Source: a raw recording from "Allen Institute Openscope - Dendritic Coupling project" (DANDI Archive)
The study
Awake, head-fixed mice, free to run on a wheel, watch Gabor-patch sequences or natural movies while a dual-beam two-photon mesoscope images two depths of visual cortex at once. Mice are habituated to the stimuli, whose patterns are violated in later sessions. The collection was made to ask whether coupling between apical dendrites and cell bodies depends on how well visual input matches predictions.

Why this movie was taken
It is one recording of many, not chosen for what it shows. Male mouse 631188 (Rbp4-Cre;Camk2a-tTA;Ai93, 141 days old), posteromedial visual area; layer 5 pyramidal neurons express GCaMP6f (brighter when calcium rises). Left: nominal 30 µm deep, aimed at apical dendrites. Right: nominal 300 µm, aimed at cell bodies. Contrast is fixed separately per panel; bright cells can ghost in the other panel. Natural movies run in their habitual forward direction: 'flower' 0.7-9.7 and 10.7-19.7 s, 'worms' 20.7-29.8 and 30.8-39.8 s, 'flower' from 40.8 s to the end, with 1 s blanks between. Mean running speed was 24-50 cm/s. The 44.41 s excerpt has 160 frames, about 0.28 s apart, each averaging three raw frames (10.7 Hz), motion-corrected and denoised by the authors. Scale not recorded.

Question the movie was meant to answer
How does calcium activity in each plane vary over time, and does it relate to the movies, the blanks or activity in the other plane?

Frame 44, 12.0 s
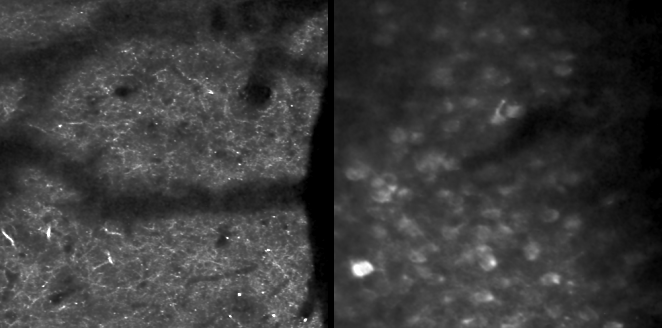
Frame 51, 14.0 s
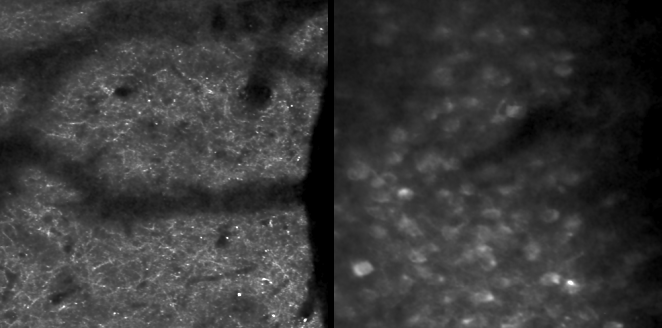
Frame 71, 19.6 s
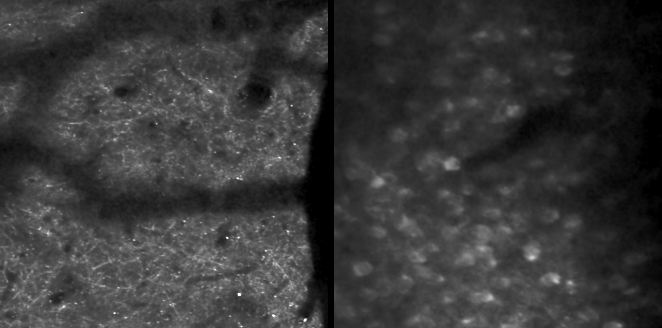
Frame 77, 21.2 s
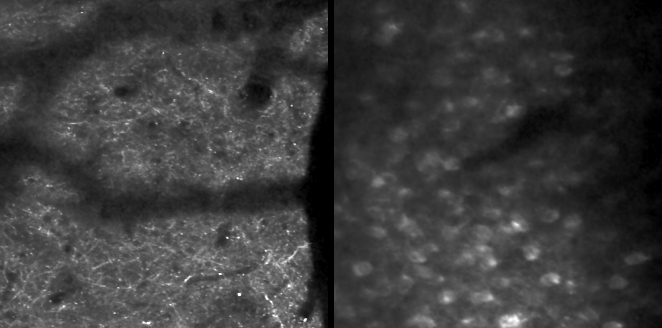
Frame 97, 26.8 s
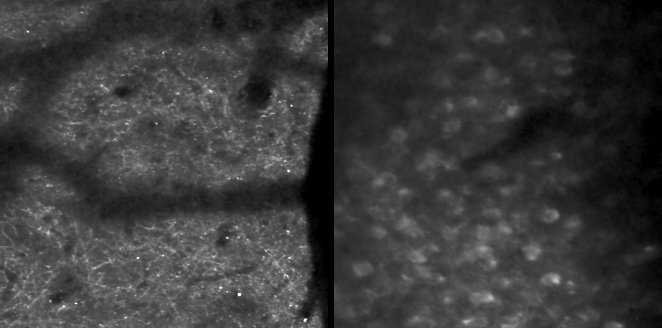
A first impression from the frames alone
One neuron fires two bursts locked to the flower clip, and only the first engages the tuft. Seen: soma and branches flare together 1.1-1.3 s into all three flower showings. The soma then rises again at 13.1 s (2.4 s into the clip) and slightly at 43.0 s (2.2 s in), with no second rise in the branches. In the first showing its unsaturated margin also kept brightening until 2.5 s after the branches had peaked. Inference: the late burst may itself be clip-locked, so coupling in one cell could switch between open and closed within about a second, depending on the moment of the clip. Known: partial loss of somatic transients before the distal tuft is reported for layer 5. A loss that repeats at the same stimulus moment would be a different claim from random attenuation. Parentage of the branches is unproven.

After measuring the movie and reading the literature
Late activity barely reaches one neuron's upper dendrites
One mouse visual-cortex neuron responded to each of three showings of a film clip together with upper branches that are probably its own, but in the two showings where its cell body clearly rose again about a second later, the branches responded far less.

The tests that would decide this claim could not be run: many repeats of the clip, late events without an early burst, and tracing of the branches. What follows concerns one cell.

In three of three showings of the 'flower' clip, a layer 5 cell body and four superficial branches brighten together a little over a second in. In two of the three, the cell body clearly rises again about a second later and the branches barely follow. The first showing cannot be judged: two branches are near a second peak when the soma margin peaks, and its late ratio swings from -5 to 32 with the decay assumed.

Clipping misled the first reader about the third showing. In unclipped pixels its late rise exceeds that of the second (415 against 243 units), and the branches keep a marginal shoulder. In the second showing a branch response is not reliably detectable once a local baseline is used. Branch signal per unit of soma was about 18-20 at onset and under 5 late; it was lower late in 24 of 24 analysis settings, but the drop ranged from about twofold to ninefold.

Is this a switch tied to the film? Two late events, both following a burst, cannot separate film moment from time since the burst. The ordinary account is that strong bursts fill the tuft and weaker or slower firing does not. In V1, about 40% of somatic transients fail to reach the distal tuft, mainly small ones. In three of four other movies, 13 of 20 moderate somatic events lacked branch signal, almost all without a preceding burst, while 23 of 23 large ones had it. These pairs were chosen for correlation, and in one movie five of seven moderate events did reach branches.

One thing resists the ordinary account: the event at 0.28 s, similar in size to the second showing's late event, has a higher ratio in every setting. But it is one event, at the start of the excerpt with its history unseen, and one branch hardly joined it.

Could processing create this? Averaging three raw frames blurs burst timing and hides firing rate; clipping flattened the soma; denoising by the authors could suppress weak, thin-branch signals more than somatic ones, and was not testable here. Gross motion and crosstalk are unlikely. The branches match this soma best in the field, which supports but does not prove parentage.

The same field nine days later was effectively silent for this cell. No paper on this dandiset was found. Seen: reduced late branch signal in two of two clear late events. Not shown: its cause.

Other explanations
1. Post-burst adaptation or delayed inhibition of the dendrite. FOR: ratio tends to fall through the response (mid 11.3, 11.1; late under 5 at the main setting). AGAINST: the mid value depends strongly on assumed branch decay (6.6-22 over settings), and no late event occurs without a first burst. About 0.3, as part of the main explanation.
2. Clip-timed gating by visual content. FOR: late somatic rises at 1.9-2.4 s in 2 showings. AGAINST: 2 events only, always after the first burst, so clip time and time since the burst are confounded; Francioni et al. found coupling unaffected by visual stimulation in V1. About 0.06.
3. Wrong parentage, or branches of two cells. FOR: no trunk traced; branches differ at 2.51 s and at 0.28 s. AGAINST: this soma is the best match in the deep field (0.94-0.96 in its surround, next cell 0.79-0.81), branches correlate 0.93-0.98 with each other, and three of four follow its 0.28 s event. About 0.15.
4. Indicator, display or sampling effects. FOR: slower assumed soma decay weakens the effect to about twofold. AGAINST: unclipped soma really rises again in 2 showings; supralinear models do not remove the deficit. About 0.15 for most of it.
5. Crosstalk or motion: soma ghost lies away from the branches; motion at most 0.1 px. About 0.03.

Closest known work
Nearest opened: PMC6974354 (Francioni et al. 2019), passages. Same: layer 5 soma and apical tuft in awake mouse visual cortex; sibling tuft branches highly correlated; about 40% of somatic transients lost to the distal tuft, mainly small ones; soma slower than dendrite; rare small branch-specific events. Differs: V1, identified morphology, coupling unaffected by visual stimulation or locomotion. Left as new: only the order effect, a lower ratio for the later of two somatic events within one movie response, in 2 of 2 clear cases in one PM cell. I did not find this in the passages read; the full paper was not read.
PMC4358988 (2015), passages: slices and model of mouse V1 layer 5, critical frequency about 90 Hz for dendritic calcium nonlinearity; a mechanism, no movie responses.
PMC8397750, abstract only: V1 movie responses are sparse episodes stable in time, not gain; no dendrites.
PMC8425515, abstract only: GABAB receptors and dendro-somatic synergy, a possible mechanism.
PMC10860604, abstract only: somata and apical dendrites under pattern violation.

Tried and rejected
Core-soma deconvolution: clipping fakes sustained activity, so unclipped pixels were used. Supralinear indicator as the whole explanation: tested, did not remove the deficit. A fixed 'fourfold' drop: rejected, since 24 settings give about 2 to 9. Full decoupling in showing 3: doubtful, a marginal shoulder remains. Late burst in showing 1: undetermined. My first count of moderate events in other movies (15 of 23) was wrong: it included the main movie and counted one soma twice; recounted as 13 of 20. In one of those movies (rec_15984376) 5 of 7 moderate events did engage branches, against a simple size rule. Pairs in other movies share the selection by correlation and unproven parentage.

